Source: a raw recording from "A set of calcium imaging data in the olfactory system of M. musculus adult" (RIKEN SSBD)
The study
In vivo two-photon calcium imaging in adult mice, at several stages of the olfactory system (sensory neuron cell bodies, their axon terminals in glomeruli, mitral/tufted cells). The collection compares activity during nasal airflow (natural breathing, artificial sniffing or continuous flow) and during odors at several dilutions.

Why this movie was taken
It is one of several odor recordings; similar ones are labelled benzaldehyde and amyl acetate. Here an anesthetized mouse expresses the calcium sensor GCaMP6f in mitral/tufted cells of the olfactory bulb; that the signal is from dendrites in glomeruli is inferred. The odor, valeraldehyde 1:1000, is inferred from the label 'Val1000'. Both panels show the same 509 x 32 µm strip, 0.66 µm per pixel. Top, gray: fluorescence, fixed contrast, lightly smoothed. Bottom: dF/F against the mean of 1-6 s, 4 µm blur: black no change, red +30%, yellow +80%, white +150% or more, blue -25%, cyan -50%. There are 478 frames, 0.084 s apart, each the mean of two scans, covering 0.0 to 39.9 s of a 40 s recording. Stimulus times are unknown and there is no breathing trace. Motion and bleaching are not corrected, and detector offset is not subtracted. The recording was not chosen for its content and may be uneventful.

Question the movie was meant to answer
Does mitral/tufted cell calcium signal change during a recording with this odor, and if so where, when and in which direction?

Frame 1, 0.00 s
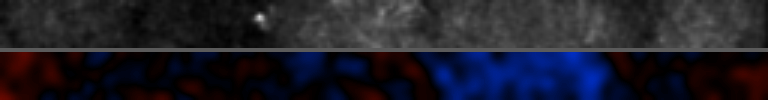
Mitral and tufted cells are the output neurons of the olfactory bulb. Each usually sends one apical dendrite into a single glomerulus, where its tuft receives glutamate from sensory axons that all carry the same odorant receptor. Periglomerular and short-axon cells adjust that input, and granule cells inhibit the output cells on their lateral dendrites, so an odor can excite one glomerulus and suppress its neighbour. Airflow alone can also drive the sensory neurons, giving breathing-locked activity. GCaMP6f brightens when calcium enters the dendrites during spiking and synaptic input, and dims when ongoing activity falls. The recording asks which glomeruli respond to valeraldehyde, when, and in which direction.

At the start, the output dendrites already differ in activity. Mottled neuropil, probably several glomerular tufts, alternates with dimmer gaps, and one compact bright spot could be a small cell body or a dendrite in cross-section. One domain about 110 µm wide, the size of a glomerulus, sits roughly 10% below its own 1-6 s mean, while its surroundings stay near theirs. Its calcium must therefore be higher at some point in those seconds; a breathing-linked or spontaneous rhythm is my guess. Without stimulus times, this low cannot be called odor inhibition.

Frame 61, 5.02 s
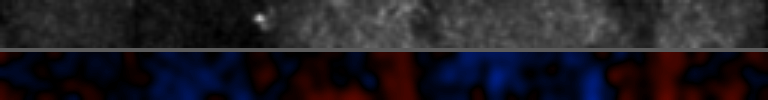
The output dendrites rise and fall in activity one glomerulus at a time, with no lasting change. The domain that began low bursts to about 20% above its mean by 0.42 s, returns to it by 1.67 s, and rises again near 3.2 s and 4.7 s by 10-13%. This supports the earlier inference that its calcium was higher within those seconds. The whole domain brightens together up to a sharp border, as expected if the tufts of sister mitral and tufted cells share input from one receptor type. Tissue movement would not easily do this, since the field shifts by less than 1 µm.

Neighbours mostly follow their own course: the domain at the far end is low at 0.84 s and high at 2.51 s, the reverse of the first, yet both are high at 4.6-4.7 s. Beneath these irregular bursts, the dim stretch beside the compact spot and the far-end tufts pulse by a few percent every 0.35 s. In anesthetized mice breathing runs at 2-4 Hz and output cells lock to it even without odor (PMC7378796), so breathing is the likely pacemaker, though there is no breathing trace. An odor response would have to be larger or longer than these swings.

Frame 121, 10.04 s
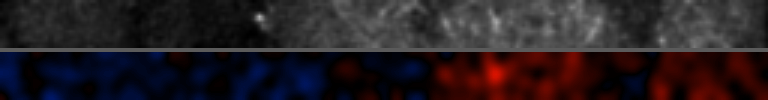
The output dendrites keep fluctuating, and nothing yet stands out as an odor response. The tufts of the domain that began low rise to about 13% above baseline at 6.69 s, drop below it by 7.53 s, reach roughly 14% below at 9.28 s and burst to about 20% above at 9.87 s. These swings are about as large as those before 5 s, and none lasts.

Single dendrites now stand out within this glomerulus-sized domain. At 5.86 s slender processes in its middle are brighter than one near the far border, which is bright by 6.69 s. These differences are small beside the shared rise and fall, so sister cells here are mostly driven together, with minor differences in excitability or inhibition.

The far-end domain is low at 6.69 s and high at 8.36 s, but over these five seconds it moves with the first domain more often than against it. That weakens a fixed opposition between them. The 0.35 s pulse continues in the dim stretch beside the spot and in the middle tufts, so all these glomeruli probably share a breathing rhythm while their slower bursts are partly independent.

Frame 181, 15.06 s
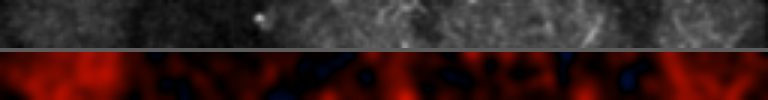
The output dendrites keep fluctuating glomerulus by glomerulus, still without a clear odor response. The tufts of the domain that began low swing quickly: they are 10-13% above baseline at 10.04-10.12 s, 14% below at 11.38 s, 15% above at 11.54 s, then 10-12% below from 13.05 to 13.38 s and high again at 13.7 and 14.22 s. The far-end domain bursts to nearly 20% at 10.12 s and is low at 10.87 and 14.22 s. Overall the two are almost uncorrelated here, so they neither move together nor truly oppose each other, as independent bursts would produce.

A dim domain at the opposite end also behaves as a unit: its dendrites are about 10% low at 11.8 and 13.4 s, burst to 17% above baseline at 14.05 s, and reach 15% at 15.06 s, up to a sharp border. Weaker labelling or a different depth may explain its dimness. At 15.06 s the far-end tufts rise by about 12% simultaneously, showing slender processes. This joint rise could begin an odor response, but a single moment within the earlier range cannot show that.

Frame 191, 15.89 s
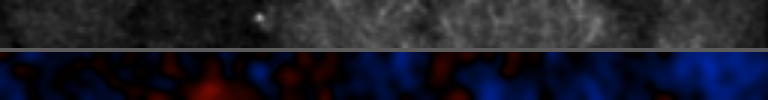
The joint rise in the dim and far-end glomeruli was brief, so it was not the start of a lasting odor response. The dim domain's dendrites return near baseline by 15.22 s, dip to about 8% below at 15.47 s, rise again by about 10% at 15.64-15.73 s and settle by 15.89 s. These two peaks are 0.6 s apart, longer than the 0.35 s pulse of the dim stretch beside the compact spot, so this glomerulus does not burst on every breath.

The glomeruli differ in timing: the domain that began low brightens broadly (about 14%) only at 15.73 s, just after the dim one, while the far-end tufts sink from 15.31 s to about 10% below baseline by 15.89 s. Different sensory drive or local inhibition could cause these offsets, and opposite directions argue against a uniform gain or focus change.

The shared pulse also has an order. Over the breaths so far, the middle tufts, those beyond the compact spot, and the domain that began low peak on average about 40 ms after the dim stretch, as if air or its mechanical pull drives their receptors at different moments of each cycle.

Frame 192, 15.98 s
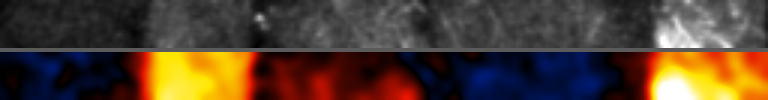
Two groups of output-cell dendrites, roughly 340 µm apart, become strongly active within one 84 ms frame, the clearest candidate so far for the start of an odor response. The far-end tufts go from about 10% below baseline to nearly 80% above, and past 150% in places, so bright branching processes appear. The dim stretch beside the compact bright spot rises about 75% across a sharply bounded 70 µm width; its weak pulses and sharp borders suggest a single glomerulus that was quiet or weakly labelled.

Mitral and tufted cells there probably fire a burst as sensory axons carrying two suitable receptor types deliver glutamate together, perhaps on one inhalation. Motion cannot easily explain this: the spot stays in place, the domain between rises only about 10%, and the one that began low stays slightly below baseline. That dip is within its earlier range, so it does not show lateral inhibition. Without stimulus times, a spontaneous or airflow-driven burst remains possible; persistence is untested.

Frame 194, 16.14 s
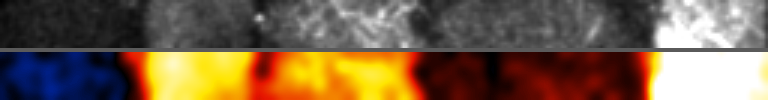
The burst recruits a third glomerulus, and the output cells respond in sequence. Tufts between the compact bright spot and the domain that began low jump from about 10% to nearly 70% above baseline by 16.06 s, showing branching processes, and hold there. The 70 µm stretch exceeds 100% at 16.06 s, then eases slightly, while the far-end tufts pass 150% across nearly their whole area, where the display can no longer show a peak. The domain that began low reaches only about 10% above baseline at 16.14 s, within its earlier range.

The stagger and the steady spot argue against motion. The middle domain's delay is at most one frame, and its dendrites already lagged the 70 µm stretch by about 40 ms in each cycle before the burst. Its usual place in the breath may therefore explain the delay better than lower receptor sensitivity, though sensitivity or local inhibition could add to it. The dim end domain is about 7% low, too little to prove inhibition. The activity has lasted under 0.2 s, so a single breath could explain it.

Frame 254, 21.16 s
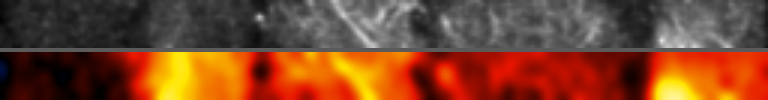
The burst has become a response lasting about 5 s in four glomeruli, delivered as a pulse on every breath. The 70 µm stretch pulses every 0.35 s, peaking at 105-135% and falling to 60-80% between pulses, so the output cells are driven afresh about 2.9 times a second, and an odor carried on each inhalation is the likeliest cause. The domain that began low joins at the second pulse (about 43% at 16.48 s), then builds over several breaths to nearly 100% at 17.57 s. Such recruitment over successive inhalations is known in glutamate input to these cells (PMC8059884).

Their time courses differ. The far-end tufts stay at the display limit until about 16.4 s, then decline; some pulses nearly fail, as near 18.5 and 20.2 s, and one corner stays highest. The 70 µm stretch declines least. Receptor adaptation or presynaptic inhibition could cause the faster decline. Within each breath the order is fixed: the middle tufts peak about 55 ms and the domain that began low about 70 ms after the 70 µm stretch. One oblique dendrite in the middle domain outlasts its neighbours, so sister cells probably differ in drive or calcium clearance.

The dim end glomerulus never joins; it averages about 3% low, hardly different from the preceding seconds.

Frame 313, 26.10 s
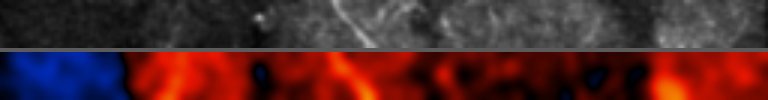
The odor-like response continues for about 10 s from its onset, then stops abruptly in one glomerulus. The 70 µm stretch pulses on every breath, with peaks easing from about 110% to 85-95%; its last pulse is at 25.85 s, after which it drains from 61% to 26% between 25.93 and 26.10 s without the usual rebound. Halving in about 0.14 s is close to what GCaMP6f allows when firing stops, so the odor may have ended. The middle tufts still pulse (about 60% at 25.85 s, 20% at 26.10 s), and their low may be an ordinary trough. The oblique dendrite again outlasts its neighbours, averaging about 70% against 40% in the last second.

The domain that began low fades to pulses of 20-30% by about 23 s, then revives to about 55% at 25.18 s, while the far-end tufts keep pulsing to 55-100% until 25.85 s. All four share the rhythm, but drive to each varies separately from breath to breath.

The dim glomerulus averages only about 4% low, rises to 9% above baseline at 23.92 s, and dips to 12-13% below at 26.01-26.10 s. Its larger bursts are absent, which hints at weak suppression; slow drift or bleaching could contribute.

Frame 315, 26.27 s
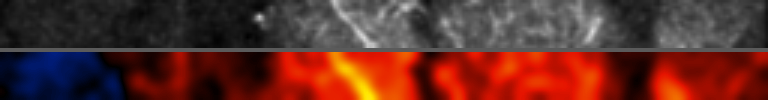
The output cells show another staggered cycle of activity: two neighbouring glomeruli rise while the other two responders fall. In the middle domain, tufts climb from about 20% to 37% above baseline within 0.17 s, and the oblique dendrite reaches about 70-80%. The domain that began low goes from about 8% to 28% across its width, and a slender process at its far border sharpens. Another breath fits this quick joint rise.

The 70 µm stretch instead falls from about 26% to 10%, missing the pulse it would have given about now, and the far-end tufts slip to about 20% after holding for one more frame. Indicator decay after a pause in firing could explain both. Opposite directions and the steady bright spot argue against motion.

The middle tufts' low at 26.10 s was therefore an ordinary trough between breaths, so only the 70 µm stretch clearly suggests that the odor has ended. The dim glomerulus recovers from about 12% to 6% low.

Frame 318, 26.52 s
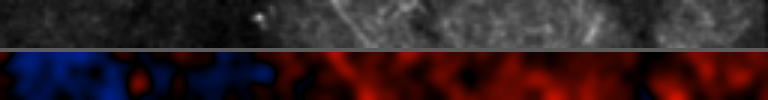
The output cells' brief burst ends almost at once: calcium drains from the two glomeruli that had just risen. In the domain that began low, tufts fall from about 28% above baseline to near it within 0.17 s, then rebound to about 10% by 26.52 s. The two lows, at 26.10 and 26.43 s, are about 0.33 s apart, matching the breathing-like rhythm. So fast a fall suggests firing nearly stopped, though the far-border process blurs and returns, so slight depth motion may deepen the trough.

The middle tufts decline without rebounding, to about 8%, and the oblique dendrite drops from about 70% to 17%, so its lead over its sister dendrites is shrinking. The far-end tufts fluctuate between 10 and 20%, which argues against a uniform gain loss.

The 70 µm stretch drains to its baseline and just below, with no sign of another pulse except a small patch at its outer edge. This strengthens the case that its odor-like drive has ended, though a later cycle could revive it. The dim glomerulus remains about 5% low.

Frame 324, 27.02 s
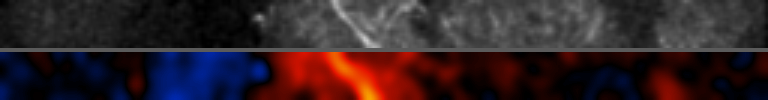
The output cells of the domain that began low fire another brief burst. Its tufts rise together from about 10% to 32% above baseline within one frame at 26.60 s, then fade to about 6% by 26.85 s. This peak follows the last by about 0.33 s, matching the breathing-like rhythm, but the next expected peak, near 26.93 s, reaches only about 9%.

The far-end tufts run opposite, about 4% low at 26.68 s and 13% high by 26.85-26.93 s, so their offset survives the fading response.

The oblique dendrite recovers to about 50% at 27.02 s, well above its sisters' 20%, so its lead was not lastingly shrinking. However, the compact spot dims in that frame, so a small focus shift may exaggerate this rise.

The 70 µm stretch misses these cycles and sinks from about 2% to 10% below baseline, consistent with lost drive and possibly post-odor inhibition, though drift or bleaching could contribute.

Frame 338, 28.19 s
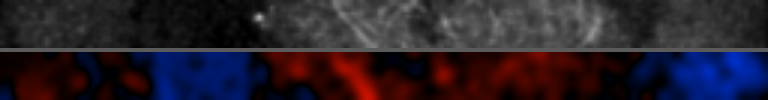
The output cells now look much as they did before the odor-like burst: most fluctuate around baseline, and strong drive has gone. The domain that began low is about 5% below baseline at 27.44 and 27.77 s, and above it at 27.60 s (about 7%) and 28.02 s (18%). The middle tufts pulse in the same rhythm, to about 20% at 27.27 and 27.69 s, so a weak breath-locked drive outlasts the strong response there. Sharper processes in the high frames mean slight depth motion may contribute.

The far-end tufts share the first dip and recovery, but sink to about 11% below baseline by 28.19 s. Post-odor inhibition is possible, but they reached similar lows before the burst. The 70 µm stretch stays about 10% low throughout and its breathing pulse has nearly vanished, a better candidate for lasting suppression or lost input.

The oblique dendrite drops to about 26% by 27.19 s, so focus probably did exaggerate its earlier brightness, but it still pulses higher than its sisters. The dim glomerulus fluctuates between about 9% low and 6% high, so steady drift or bleaching alone cannot explain its lows.

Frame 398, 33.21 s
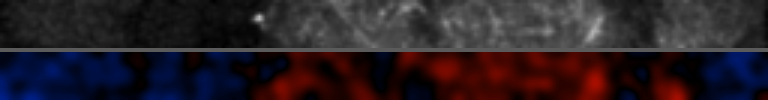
The output cells return to baseline activity, with no second odor-like response, but the far-end tufts become more active than the rest. They burst about once per 0.34 s breath from 30.4 s to 32.9 s, with peaks of 15-30% (29% at 31.12 s, about 50% in one corner), larger than nearly all their bursts before 15.9 s. Stronger airflow-driven input or raised excitability after the odor could cause this; whether it lasts is unknown. The domain that began low mostly follows its own course: slightly low at 30.70 s, it bursts to 20% up to its sharp borders at 31.5 s, and is about 10% low at 32.37 s.

The middle tufts and their oblique dendrite still pulse at 28.36 s (about 20% and 40%) and settle near baseline by 28.9 s, so their prolonged activity has ended, apart from small pulses. The 70 µm stretch stays 10-12% low until about 31 s, then eases to 4-5% low, and its weak breathing pulse returns, as if its suppression or loss of input is fading.

The dim glomerulus is about 10% low at 29-30 s and 31.9 s, long after the response, but 8-10% high at 32.5-32.9 s. This weakens the case for odor suppression there.

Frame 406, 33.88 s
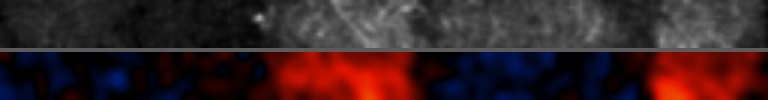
The output cells of the middle domain and the far-end tufts end this interval in a joint burst. The far-end tufts go from about 6% below baseline at 33.63 s to 9% above it at 33.79 s, reaching 18% on average and 30-40% in places by 33.88 s. The middle tufts jump from about 8% to 21% in the last frame, with their oblique dendrite highest at about 30%. Strong shared sensory input, perhaps one inhalation, could drive both; the 70 µm stretch stays near baseline, so this does not repeat the odor-like response, and its persistence is untested.

The domain that began low falls from about 9% high to 6% low by 33.79 s, again opposing the far-end tufts. Its far-border process blurs then, so a focus shift may contribute, but that blur barely changes while the middle tufts brighten.

The dim glomerulus swings from about 9% low at 33.29 s to 8% high by 33.54 s, so slow drift or bleaching cannot explain its recent low.

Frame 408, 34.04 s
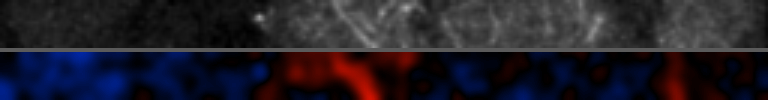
The output cells' joint burst was a single brief cycle, not a second odor-like response. The far-end tufts fall from roughly 18% above baseline to 11% at 33.96 s and near baseline by 34.04 s, except one narrow streak, while the middle tufts drop from about 20% to 7%. Such a fall within 0.17 s is near the limit of GCaMP6f's decay, so firing probably almost stopped, as between two breaths. The middle domain's oblique dendrite again declines more slowly, from about 33% at 33.96 s to 20%.

The domain that began low rises only to about 5% at 33.96 s, then slips to just below baseline with the others, so its opposition to the far-end tufts lasts one frame. Its far-border process sharpens in that frame, so a slight focus shift may contribute to these changes.

The dim glomerulus sinks about 8% below baseline, and the 70 µm stretch dips about 4%; both match earlier lows, so neither shows new inhibition.

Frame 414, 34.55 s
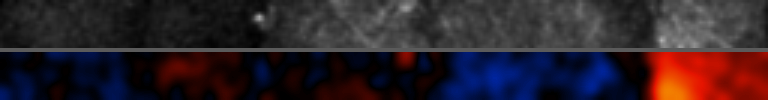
The output cells go through another staggered cycle, ending in a strong burst confined to the far-end tufts. These first rise weakly at 34.21 s (about 12%), together with the domain that began low (17%), then both subside. By 34.55 s the far-end tufts jump within one frame to about 27%, and 45-55% in one corner, while the other domain sits about 8% low. Far-end peaks at 33.88, 34.21 and 34.55 s keep to the breathing-like rhythm, though their strength varies from cycle to cycle. Each breath therefore seems to drive a different mix of glomeruli, so the two domains rise together on one cycle and part on the next.

The dim glomerulus peaks at only about 4% one frame after the first rise, and the 70 µm stretch reaches about 4% at the end, so this falls well short of the earlier odor-like response. The oblique dendrite settles to baseline by 34.38 s. The compact spot dims at 34.21 s, so a focus shift may contribute to that first rise.

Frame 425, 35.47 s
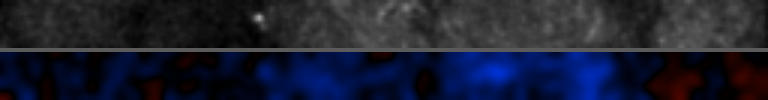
The output cells' far-end burst fades quickly, so it too was one brief cycle. Those tufts drop from about 27% above baseline to 9% by 34.71 s and about 4% below it by 34.96 s, while one corner stays higher than the rest, as it did in earlier bursts. Dendrites there probably receive stronger drive or clear calcium more slowly. The cycle due near 34.88 s is almost absent, about 9% in that corner only, but the next rise at 35.22 s (11%, and 24% in the corner) arrives on time, two cycles after 34.55 s. The rhythm therefore keeps its timing while one breath drives these cells too weakly to see.

The oblique dendrite brightens again to about 27% at 34.71 s, well above its sisters' 8%, and fades by 34.96 s. A private burst is possible, but slender processes nearby sharpen too, so focus probably contributes.

The domain that began low shows no broad peak and ends about 10% low, while the middle tufts sink about 6% low. The dim glomerulus reaches only about 7% at 35.30 s. All lie within pre-burst ranges, showing no renewed odor-like drive.

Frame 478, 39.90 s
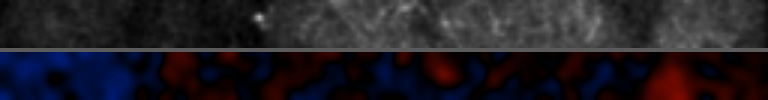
The output cells end the recording near their starting activity, except that the far-end tufts burst repeatedly and strongly. They reach 15-33% on many breaths, with peaks at 36.30, 37.64, 37.98, 38.73, 39.06 and 39.48 s; the strongest, at 37.64-37.73 s, averages about 33% and 60-70% in the raised corner. From 34 s their mean is about 7% above baseline, and their brightest moments are about twice those before 15.9 s. Each burst is brief, so the cells are driven harder on each breath; lasting sensitization, residual odor or a change in airflow could explain it.

The domain that began low is about 8% low at the 37.64 s peak, so those bursts can be private to one glomerulus. It fires its own strong burst at 39.48 s, about 28% across its width, with the far-end tufts about 20% up in the same frame, and is near baseline by 39.73 s. No other large rise accompanies it, so this is not renewed odor drive.

The corner is highest throughout, about 18% up on average; sideways tissue movement is too small to explain that. The dim glomerulus peaks at 14% at 36.97 s, then ends about 6% low. The 70 µm stretch is back at baseline with its normal pulse, so its possible post-odor suppression has lifted. The burst from 15.98 to about 26 s remains the only sustained, multi-glomerular excitation.

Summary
Mitral and tufted cells send apical dendrites into glomeruli, where sensory axons of one receptor type excite them and local interneurons shape that drive. GCaMP6f reports the resulting dendritic calcium. Until about 15.9 s, glomerulus-sized domains burst separately by 10-20%, over a weak shared pulse every 0.35 s that is probably breathing. At 15.98 s the far-end tufts and a quiet, 70 µm wide glomerulus brightened within one frame, to nearly 80% above baseline and soon beyond 100%. The middle glomerulus joined by 16.06 s; the domain that began low joined on the second pulse (16.48 s) and peaked at 17.57 s. All four then pulsed about 2.9 times a second, in a fixed order and with different rates of decline, until about 25.9 s. The 70 µm glomerulus then sank 10-12% below baseline, lost most of its pulse until about 31 s, and recovered by 34 s. The middle tufts faded by about 29 s. The far-end tufts burst more strongly than before the response from about 30.4 s to the end, and the domain that began low burst alone at 31.5 s and with them at 39.48 s. By 39.90 s most dendrites were near baseline.

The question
Largely answered. Output-cell calcium clearly changes: four glomeruli are excited from 15.98 to about 26 s, starting with the far-end and 70 µm glomeruli. The 15.98 s frame shows the onset; 16.06, 16.48 and 17.57 s show recruitment, and 25.85-26.5 s the end. Sharp glomerular borders, staggered onsets and tissue shifts below 1 µm argue against motion. Decreases are smaller: the 70 µm glomerulus falls about 10% after the response and recovers, so bleaching cannot explain it. The dim end glomerulus averages only 3-4% low during the response and is lower afterwards, with its larger bursts missing from 16 to about 32 s, so suppression there is weak and unproven. Recordings of the same field with benzaldehyde and amyl acetate also begin to respond at about 16 s, and several of their responses stop or change at about 26 s. A common odor delivery of about 10 s is therefore the likeliest cause, with a different set of glomeruli for each odor: the far-end tufts respond to amyl acetate but not benzaldehyde. Without stimulus times, a blank trial or repeats, a share from airflow or valve opening cannot be excluded.

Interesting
1. The response is a train of breath-like pulses with a fixed order. The middle tufts peak about 55 ms and the domain that began low about 70 ms after the 70 µm glomerulus, and both lagged it by about 40 ms before the response too. Output cells are known to lock to breathing without odor (PMC7378796). I am confident of the rhythm and order here, less so that breathing is its cause. The late recruitment of the domain that began low, over several pulses, is separate and resembles known facilitation of glutamate input (PMC8059884). Recording nasal flow, with sensory axon terminals imaged too and artificial sniffing at several rates, would test both.

2. The 70 µm glomerulus dropped below baseline and nearly lost its pulse for about 5 s after the response. This could be post-odor inhibition or loss of ongoing sensory drive; in other work, suppressed calcium in these cells was nearly always accompanied by reduced glutamate input (PMC8059884), which favours lost drive. After amyl acetate the same stretch instead becomes strongly active from about 27 s, so the aftermath depends on the odor. I am fairly sure of the dip. Imaging glutamate on these dendrites, with blank trials and local blockade of GABA receptors, would test it.

3. One oblique dendrite in the middle glomerulus stayed brighter than its neighbours, increasingly so as the response went on (about 73% against 62% in the first second, 72% against 41% in the last). Diverse timing among sister tufted cells of one glomerulus is known (PMC6597857). I am fairly sure it differs; a few single-frame peaks, such as 27.02 s, are probably exaggerated by focus. Volume imaging with sparse labelling, tracing it to its cell body, would test this.

